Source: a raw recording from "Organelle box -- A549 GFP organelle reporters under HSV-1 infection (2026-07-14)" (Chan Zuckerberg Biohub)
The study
Live A549 human lung adenocarcinoma cells, each well carrying one GFP-tagged organelle marker, are left uninfected or infected with mCherry-tagged herpes simplex virus 1 at MOI 3 and imaged on a spinning-disk confocal every 3 h.

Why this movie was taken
It is one field of an uninfected control well (A2), one of 18 control fields to set beside 32 infected fields with this marker; it was not chosen for what it shows. Top left: GFP, labelled EDC4 (P-bodies), but the name is doubtful; the line may have been swapped with ATG101 (autophagosome formation sites). Top right: label-free phase, one plane. Bottom left: the virus's mCherry channel, one plane; no virus was added to this well. Bottom right: Hoechst (DNA), one plane. Seven frames at 0, 3, 6, 9, 12, 15 and 18 h after virus was added to the infected wells; 0.351 µm per pixel. GFP is a maximum projection that may not span the cells' depth. Fluorescence uses fixed contrast with gamma 0.7 and can saturate; bleaching, drift and focus are uncorrected. Cells can move, divide or detach unseen between frames.

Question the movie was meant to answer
Without infection, how do the GFP pattern, cell shape, cell number and nuclei behave over 18 h?

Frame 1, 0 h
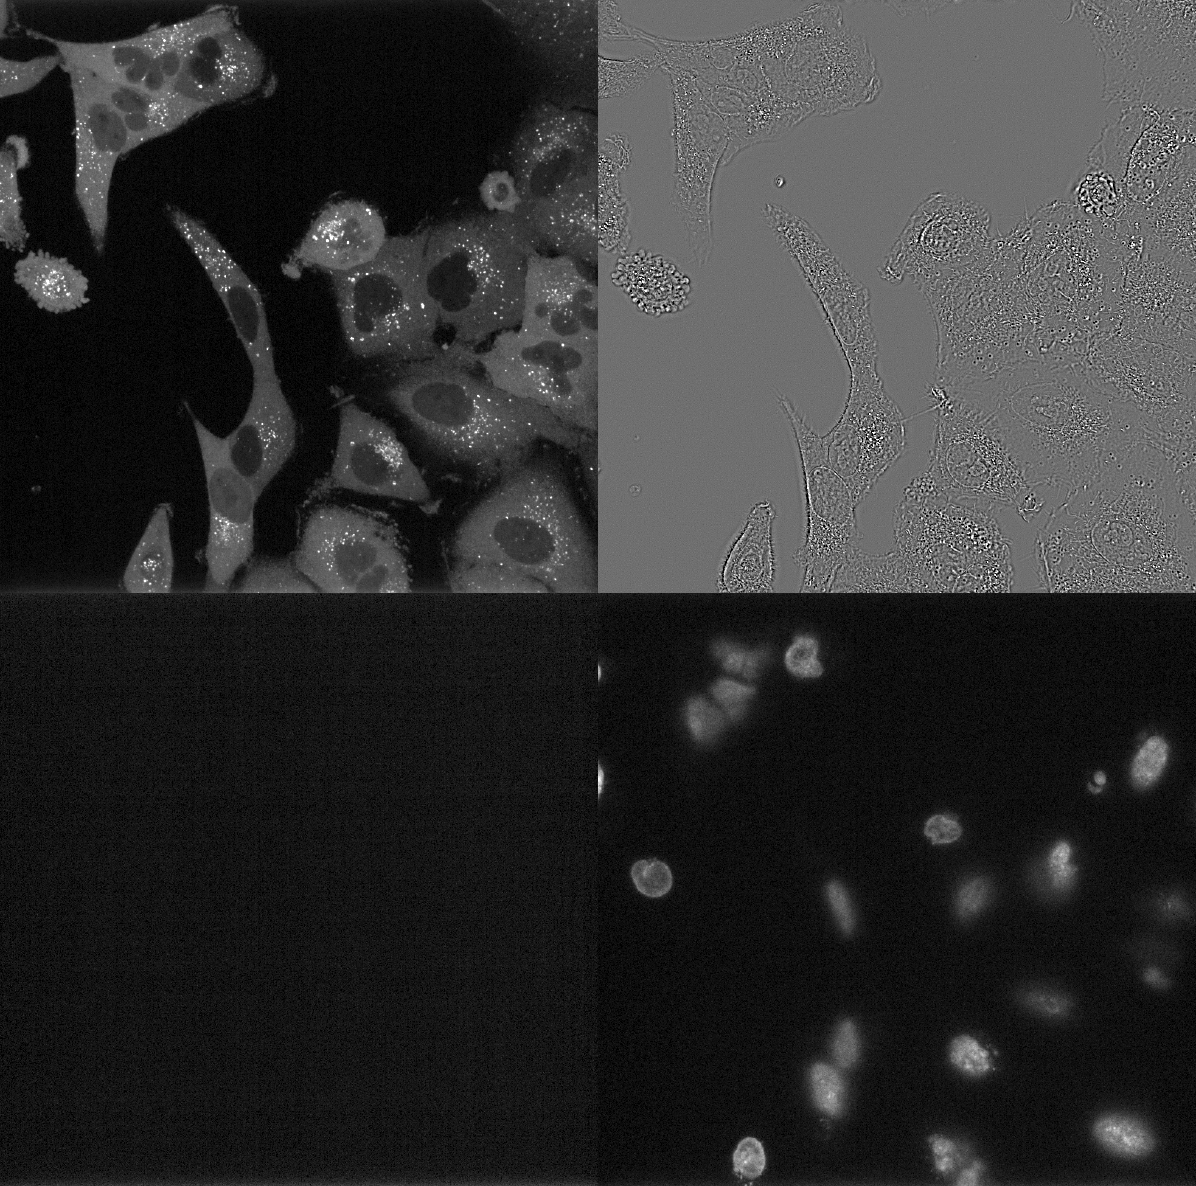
These are A549 lung epithelial cells in a sparse culture covering about half the field, with an epithelial-like sheet on one side and open substrate where other cells stretch into spindles. Each cell holds the GFP-tagged protein in two pools: a diffuse cytosolic one, largely kept out of the nucleus, and roughly ten to thirty distinct cytoplasmic puncta. If the tag is on EDC4, a scaffold for mRNA decapping, the puncta are P-bodies, condensates that exchange protein with the cytosol and shift with translation and stress. If it is on ATG101, they would mark ULK1-complex sites where autophagosomes begin. Mammalian cells typically hold only three to nine P-bodies, although numbers vary [PMC3534667], so this abundance does not favour EDC4; tagging and detection differ between studies, and appearance cannot settle the marker.

The well tests how much this pattern, and the cells themselves, change without virus; the mCherry channel is empty, as expected. The population is already varied. Puncta crowd beside the nucleus in some cells and scatter along the elongated ones, several cells have lobed or multiple nuclei, and a few nuclei have small Hoechst-stained specks beside them. One isolated cell is rounded and knobbly, yet its nucleus is intact, so it may be poorly spread or detaching rather than in metaphase. A small round cell by the sheet has compact, fragmented DNA, probably apoptotic. Some rounding and death therefore precede any time course, and most cells are spread and attached.

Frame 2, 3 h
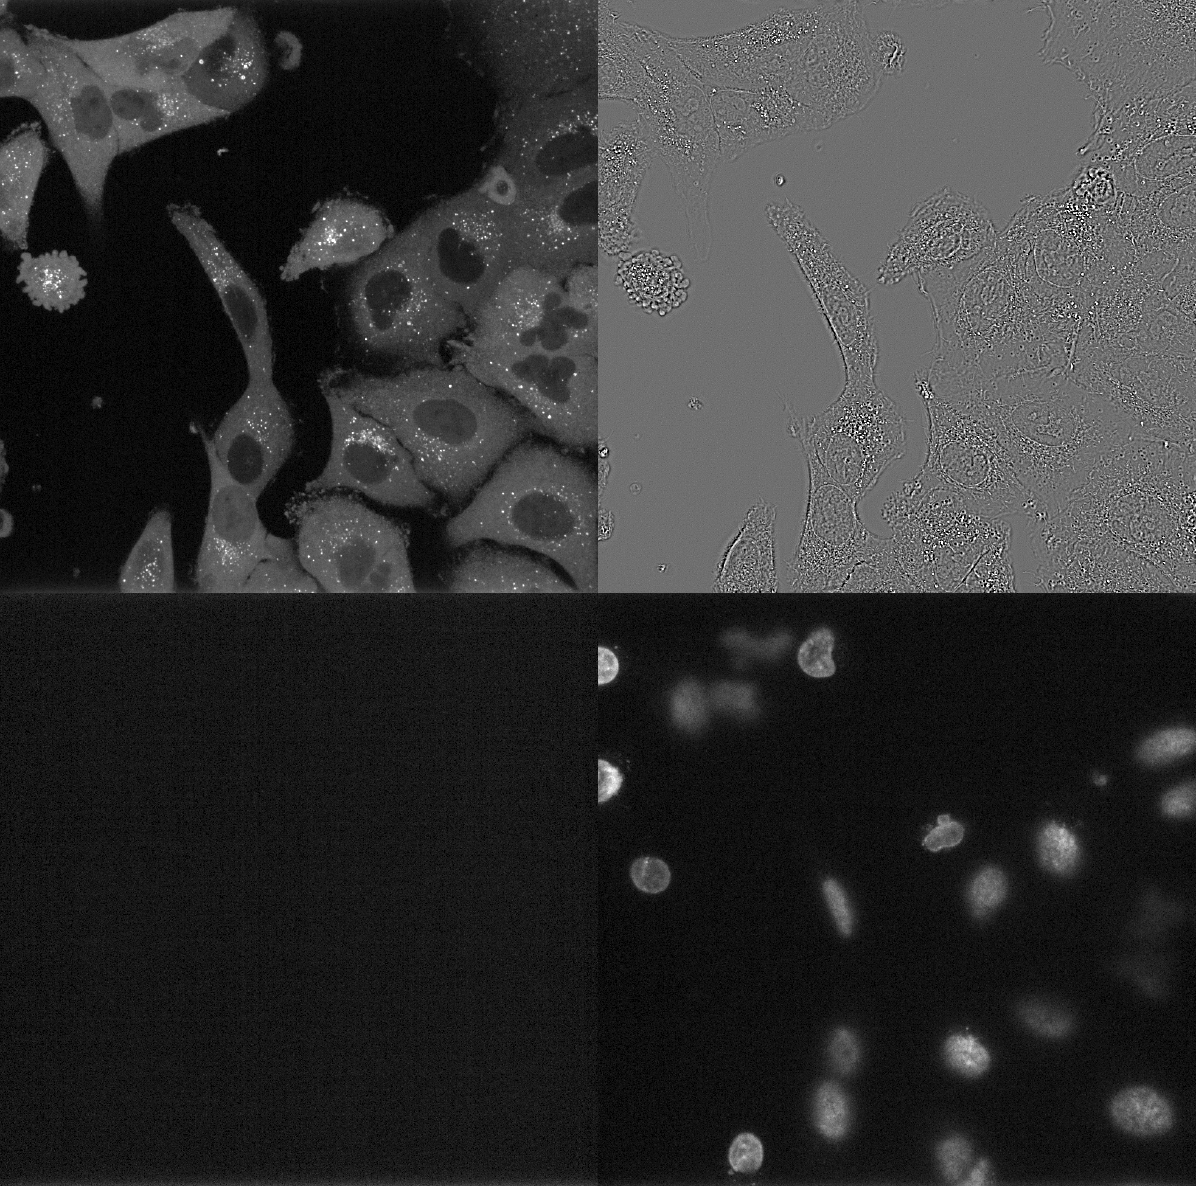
The cells are mostly crawling and changing shape, with no division visible. The small triangular cell and its larger neighbour have met along a narrow seam, as migrating epithelial cells do when they close gaps. The rounded cell at the sheet's edge has drawn out into a teardrop, and other cells have moved in from the far side to join the multinucleate group. The spindle cells have hardly moved.

The GFP puncta persist, often still beside the nucleus, but they have dimmed: the brightest class falls by about a quarter across the field while the total number detected is unchanged, and the tail of the multinucleate group has lost most of its puncta. Diffuse GFP shows no general fall in cells that can be followed, so bleaching is an unlikely cause. Protein may have moved from puncta to the cytosol as the cells recovered from handling, which is a guess; a projection that samples a different depth could look the same.

The isolated knobbly cell remains rounded with an intact, undivided nucleus, which further weakens a metaphase reading. The presumed apoptotic cell still has a round body around a small, faint DNA remnant; breakdown may be continuing, but a single Hoechst plane could also miss part of the DNA. mCherry stays empty, so none of this needs virus.

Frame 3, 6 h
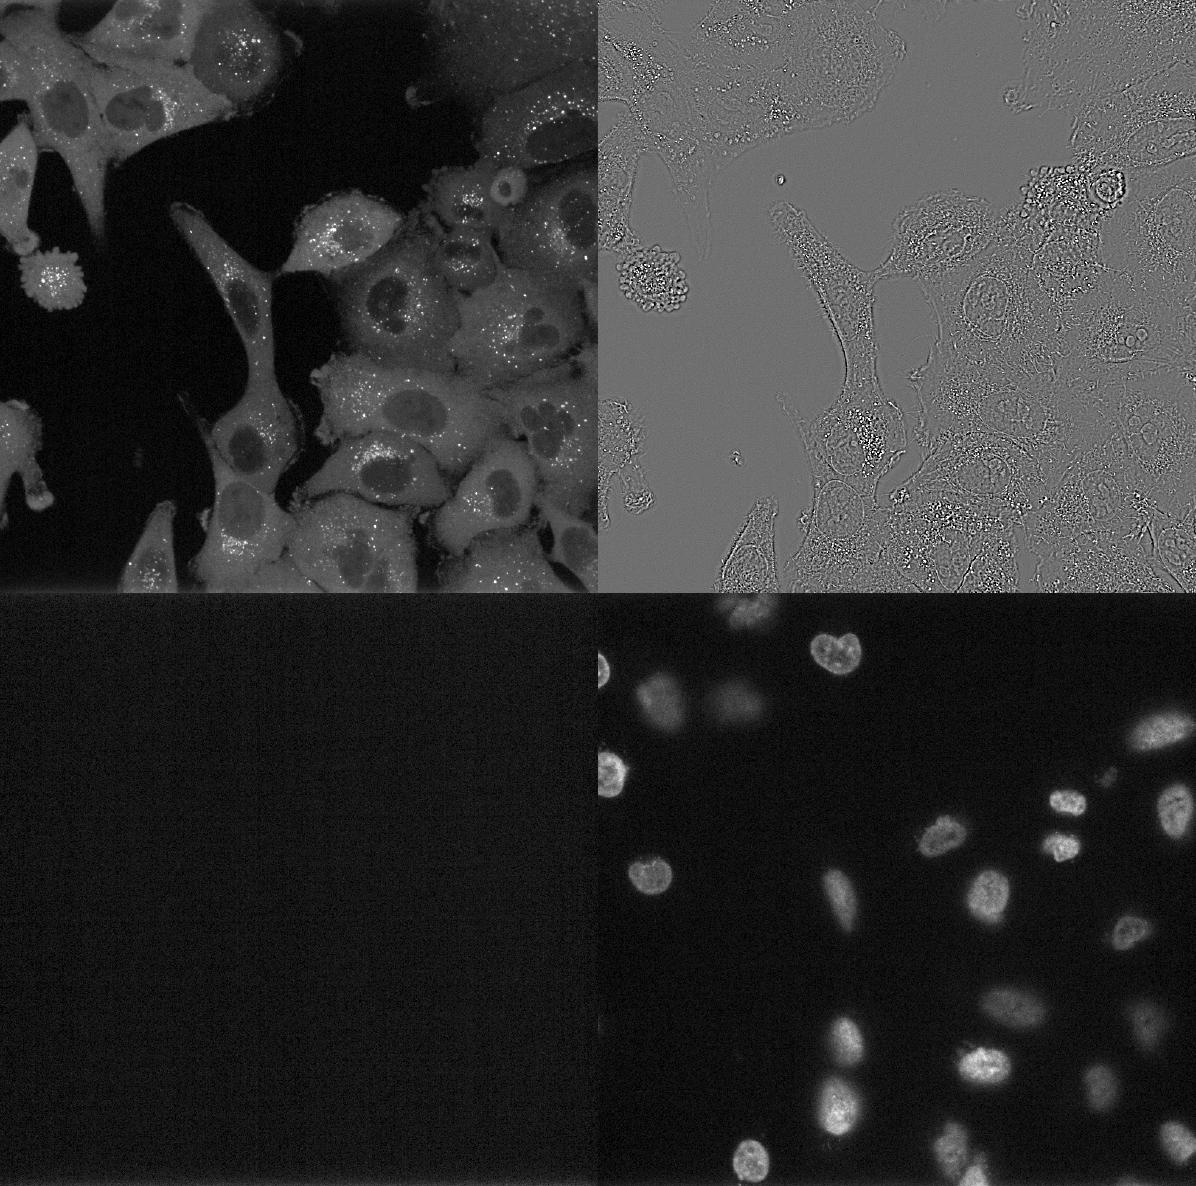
At least one sheet cell has divided since 3 h. Where a single nucleus sat beside the dying round cell, there are now two small, bright, compact nuclei, each in its own small cell, as expected of daughters early in G1. The upper daughter is still rough-surfaced and probably respreading. Both already contain GFP puncta; in other cells P-bodies largely disperse in mitosis and re-form afterward, but mitosis itself fell between frames. The large cell at the sheet's lower edge probably divided too, since two cells with smaller nuclei now flank its former position, though migration could mimic this.

The sheet is also rearranging: the two cells with lobed nuclei have shifted apart, and the seam-sharing pair has turned. The teardrop cell now reaches the spindle through a thin process.

Puncta remain plentiful, so the earlier dimming has not become progressive loss. The knobbly cell persists with an undivided, now notched nucleus. Without virus, division, movement and death coexist.

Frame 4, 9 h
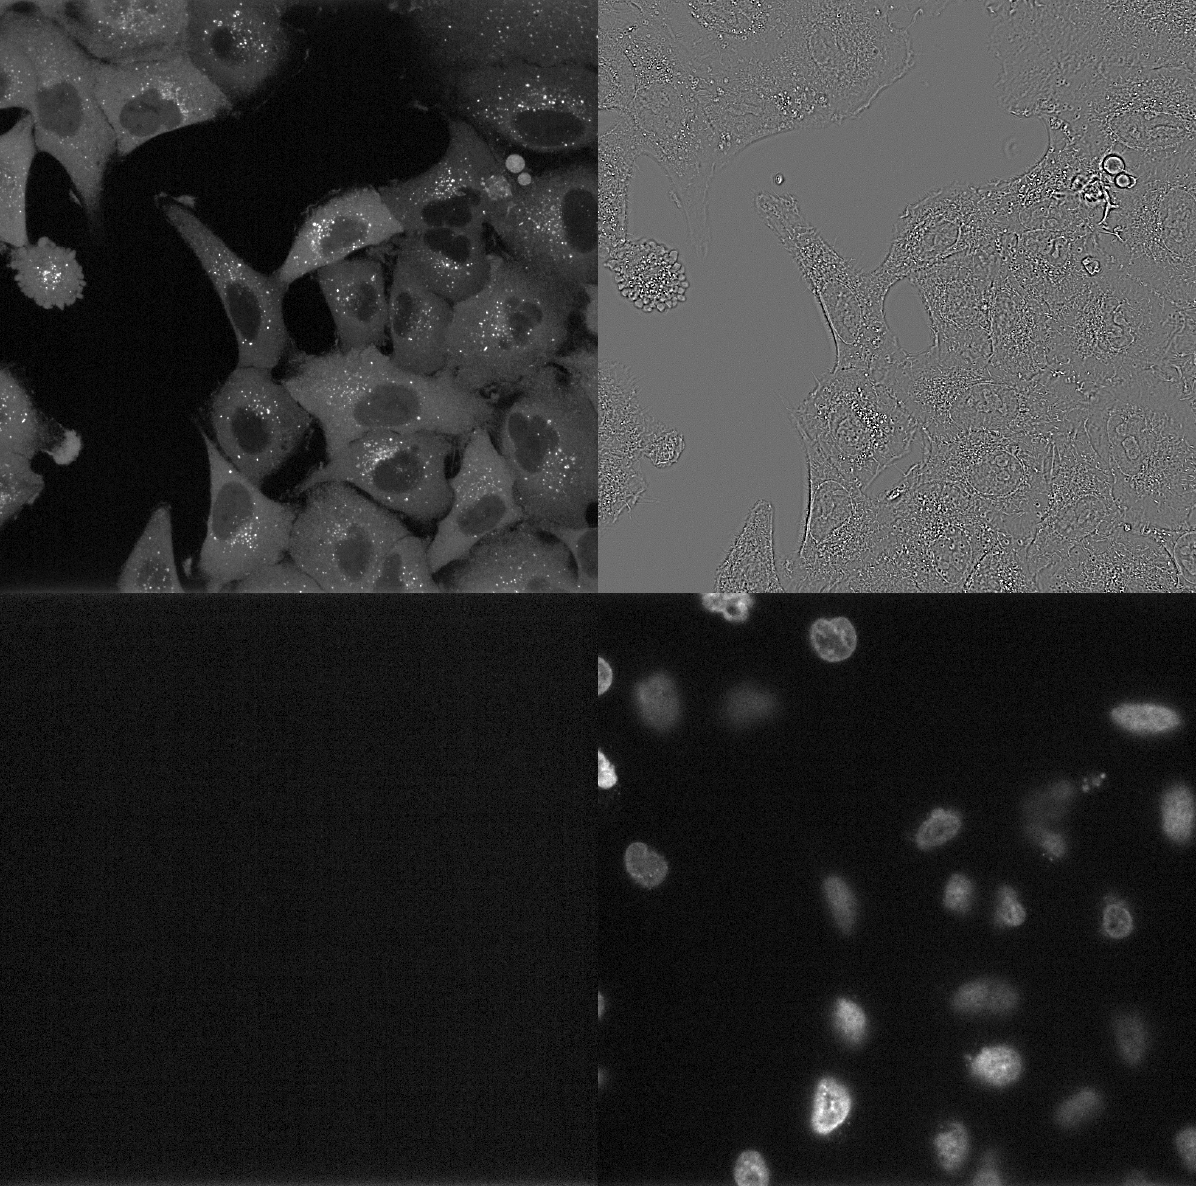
A second sheet cell has divided: the large single-nucleus cell below the teardrop has been replaced by two narrower cells, each with a smaller nucleus. Both are already flat and contain GFP puncta, so mitosis and respreading fit within 3 h, and any mitotic dispersal of the puncta has already reversed.

The earlier pair of daughters has spread into the sheet, the upper one reaching toward its neighbour across the open edge. Their nuclei have expanded from compact to broad, lobed shapes, as chromatin decondenses in G1. Their Hoechst signal is now faint, probably because the flattened nuclei lie largely outside the single imaged plane rather than because DNA was lost.

The neighbouring dying cell has broken into round bodies with scattered DNA specks, which strengthens the apoptosis reading. A sheet cell has extended to the spindle's base, enclosing a patch of bare substrate that probably also reflects reshaping around the division. The knobbly cell persists with an intact nucleus, and puncta show no population-wide change.

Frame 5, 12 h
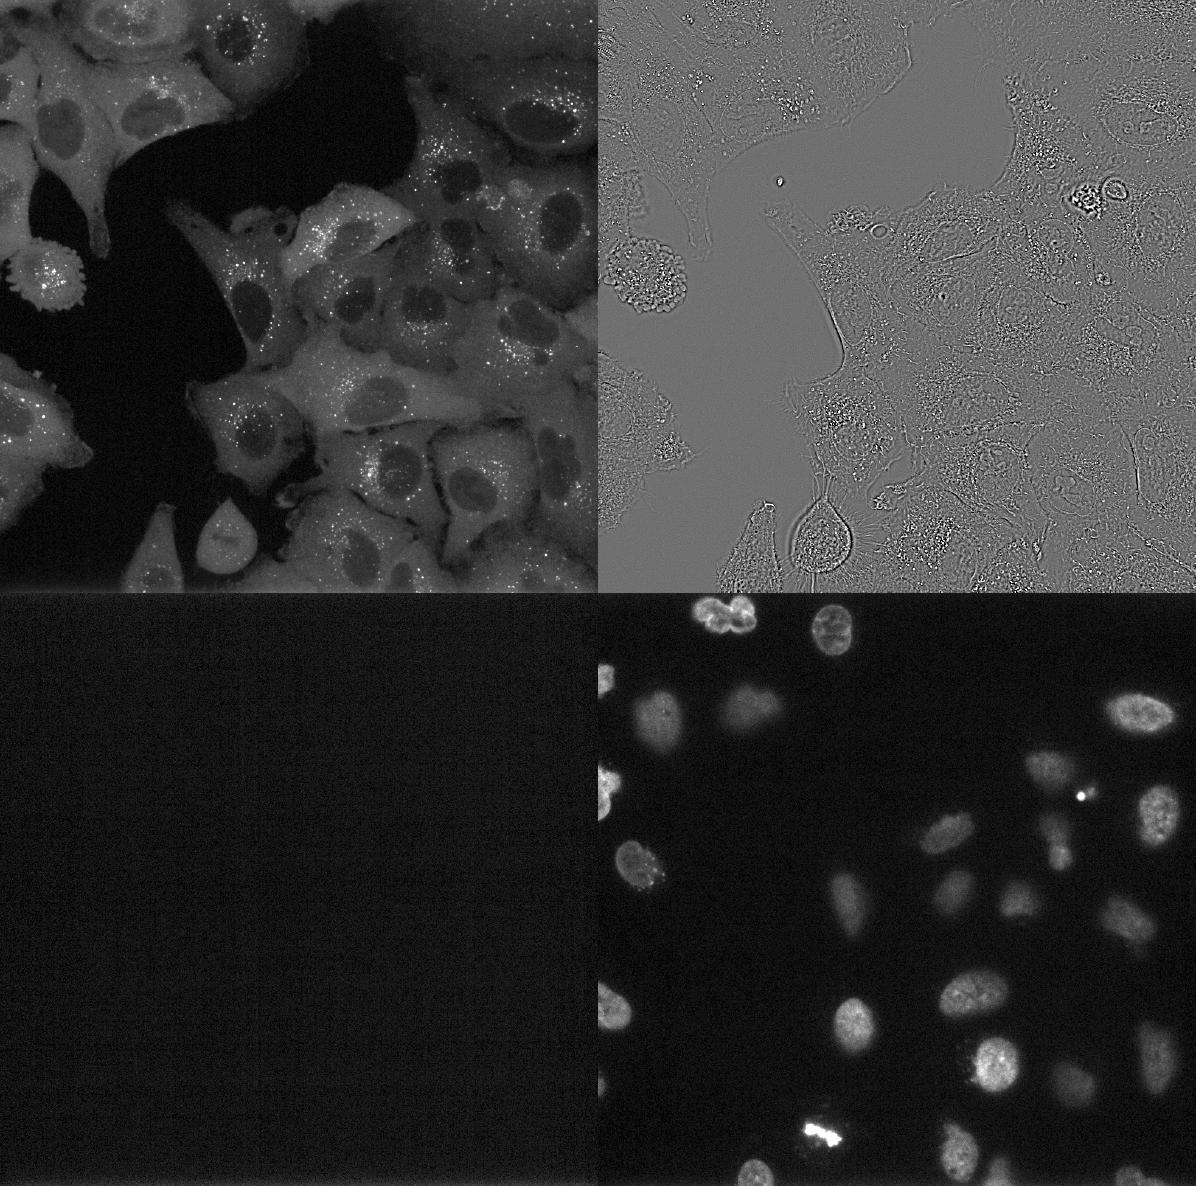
Mitosis is now caught directly: the cell at the sheet's lower edge, spread and interphase at 9 h, has rounded up and its chromosomes form a short, very bright bar, probably a late-prometaphase or metaphase plate seen edge-on. Fine retraction fibres still tether it to the substrate. The nuclear envelope has evidently broken down, since GFP now fills the cell and is excluded only around the chromosomes. Its bright juxtanuclear cluster is gone, from about nine bright puncta to one, but roughly ten to fifteen faint ones remain scattered through the cytoplasm, so dispersal is incomplete. P-bodies became undetectable in mitotic U2OS cells [PMC3534667], and ULK1 and ATG13 were diffuse in mitotic HeLa cells [PMC7282624], so the change does not discriminate between the two candidate markers; the GFP stack may also miss part of a rounded cell.

The 9 h daughters have larger nuclei and, with a broadened spindle cell, have closed the gap between them. The earlier daughters' nuclei are clearer in Hoechst, supporting the focal-plane explanation. Apoptotic DNA is now in compact bodies, one very bright. The knobbly cell's nucleus remains undivided, with clear Hoechst specks alongside it. Similar specks lie beside healthy-looking nuclei and around the mitotic chromosomes, so they are weak evidence of damage. Interphase puncta persist.

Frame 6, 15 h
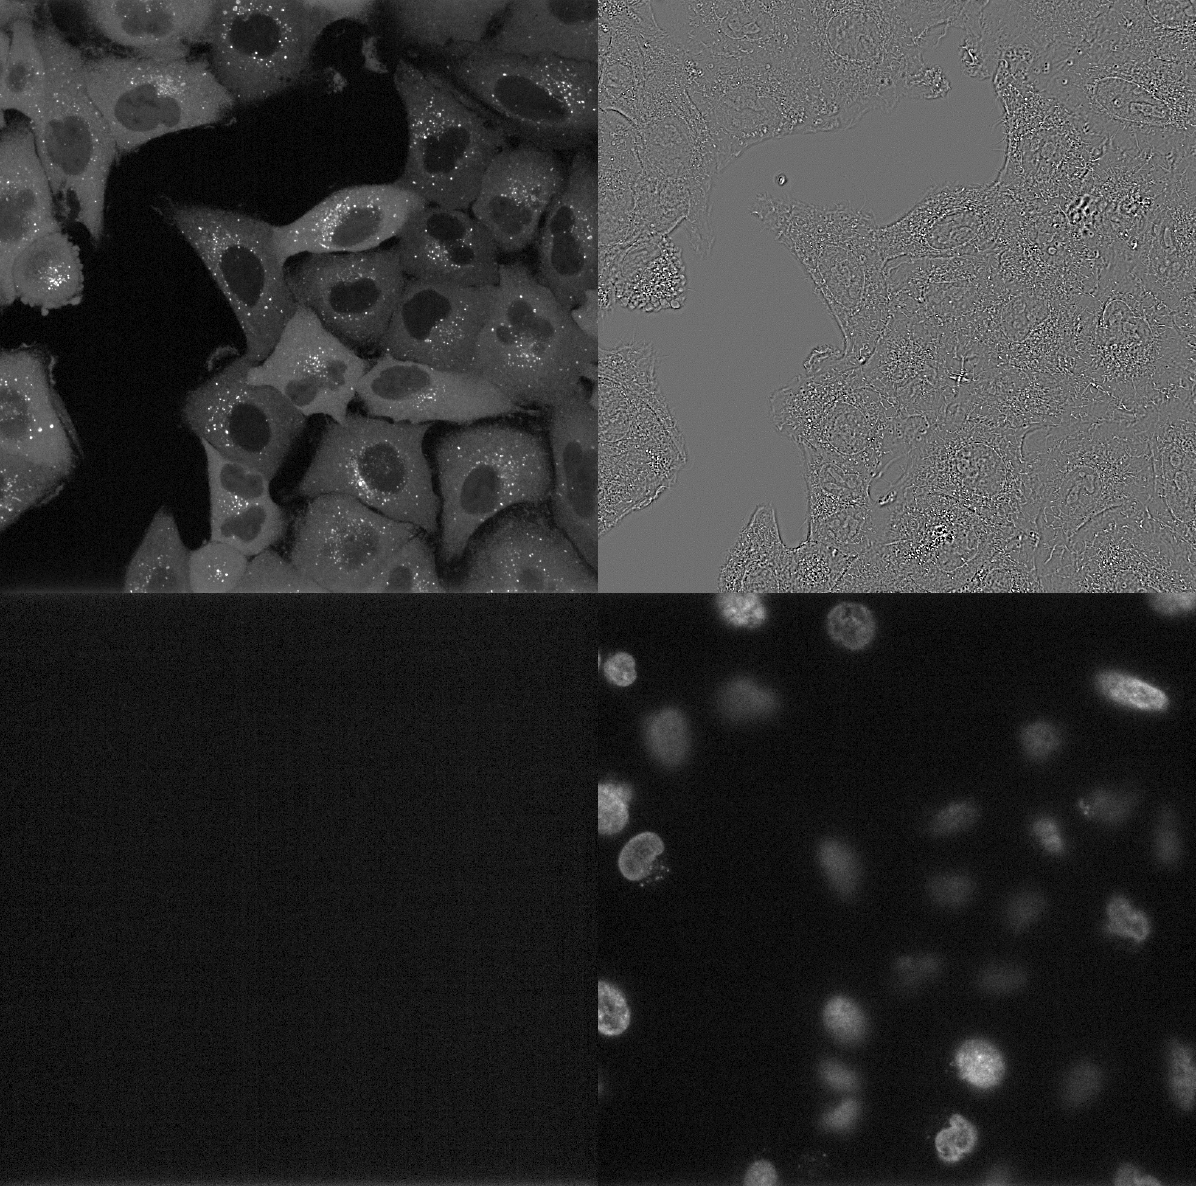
The sheet is still proliferating, but the 12 h mitosis seems to have ended without normal separation. The metaphase cell has been replaced by two lobed nuclei stacked in what looks like one cytoplasm, with no GFP or phase boundary between them, so segregation and nuclear reassembly took under 3 h while cytokinesis probably failed or is incomplete. Both nuclei exclude GFP and a bright cluster of puncta sits between them, so the loss at metaphase was transient. That fits P-bodies re-forming after mitosis but does not settle the marker's identity. A newly visible rounded body, about 20 µm across, presses against this cell at the field's edge. It holds bright puncta and small DNA specks but no visible nucleus; it could be anucleate cytoplasm pinched off in the division, or a neighbour whose nucleus lies out of view.

Two more divisions probably occurred unseen: the bright, large-nucleus cell mid-sheet and the large cell beside the apoptotic remains have each given way to two cells with smaller, dimmer nuclei. One mid-sheet daughter's nucleus looks lobed, as the 9 h daughters' did.

The knobbly cell has lost most of its spikes and now abuts its neighbour. Its nucleus is kidney-shaped but intact, with DNA specks still alongside, which argues against imminent death; the specks' origin is unknown. In the imaged plane only faint specks of the apoptotic DNA remain, beside a sheet cell's nucleus and perhaps engulfed. Interphase puncta persist and mCherry stays empty.

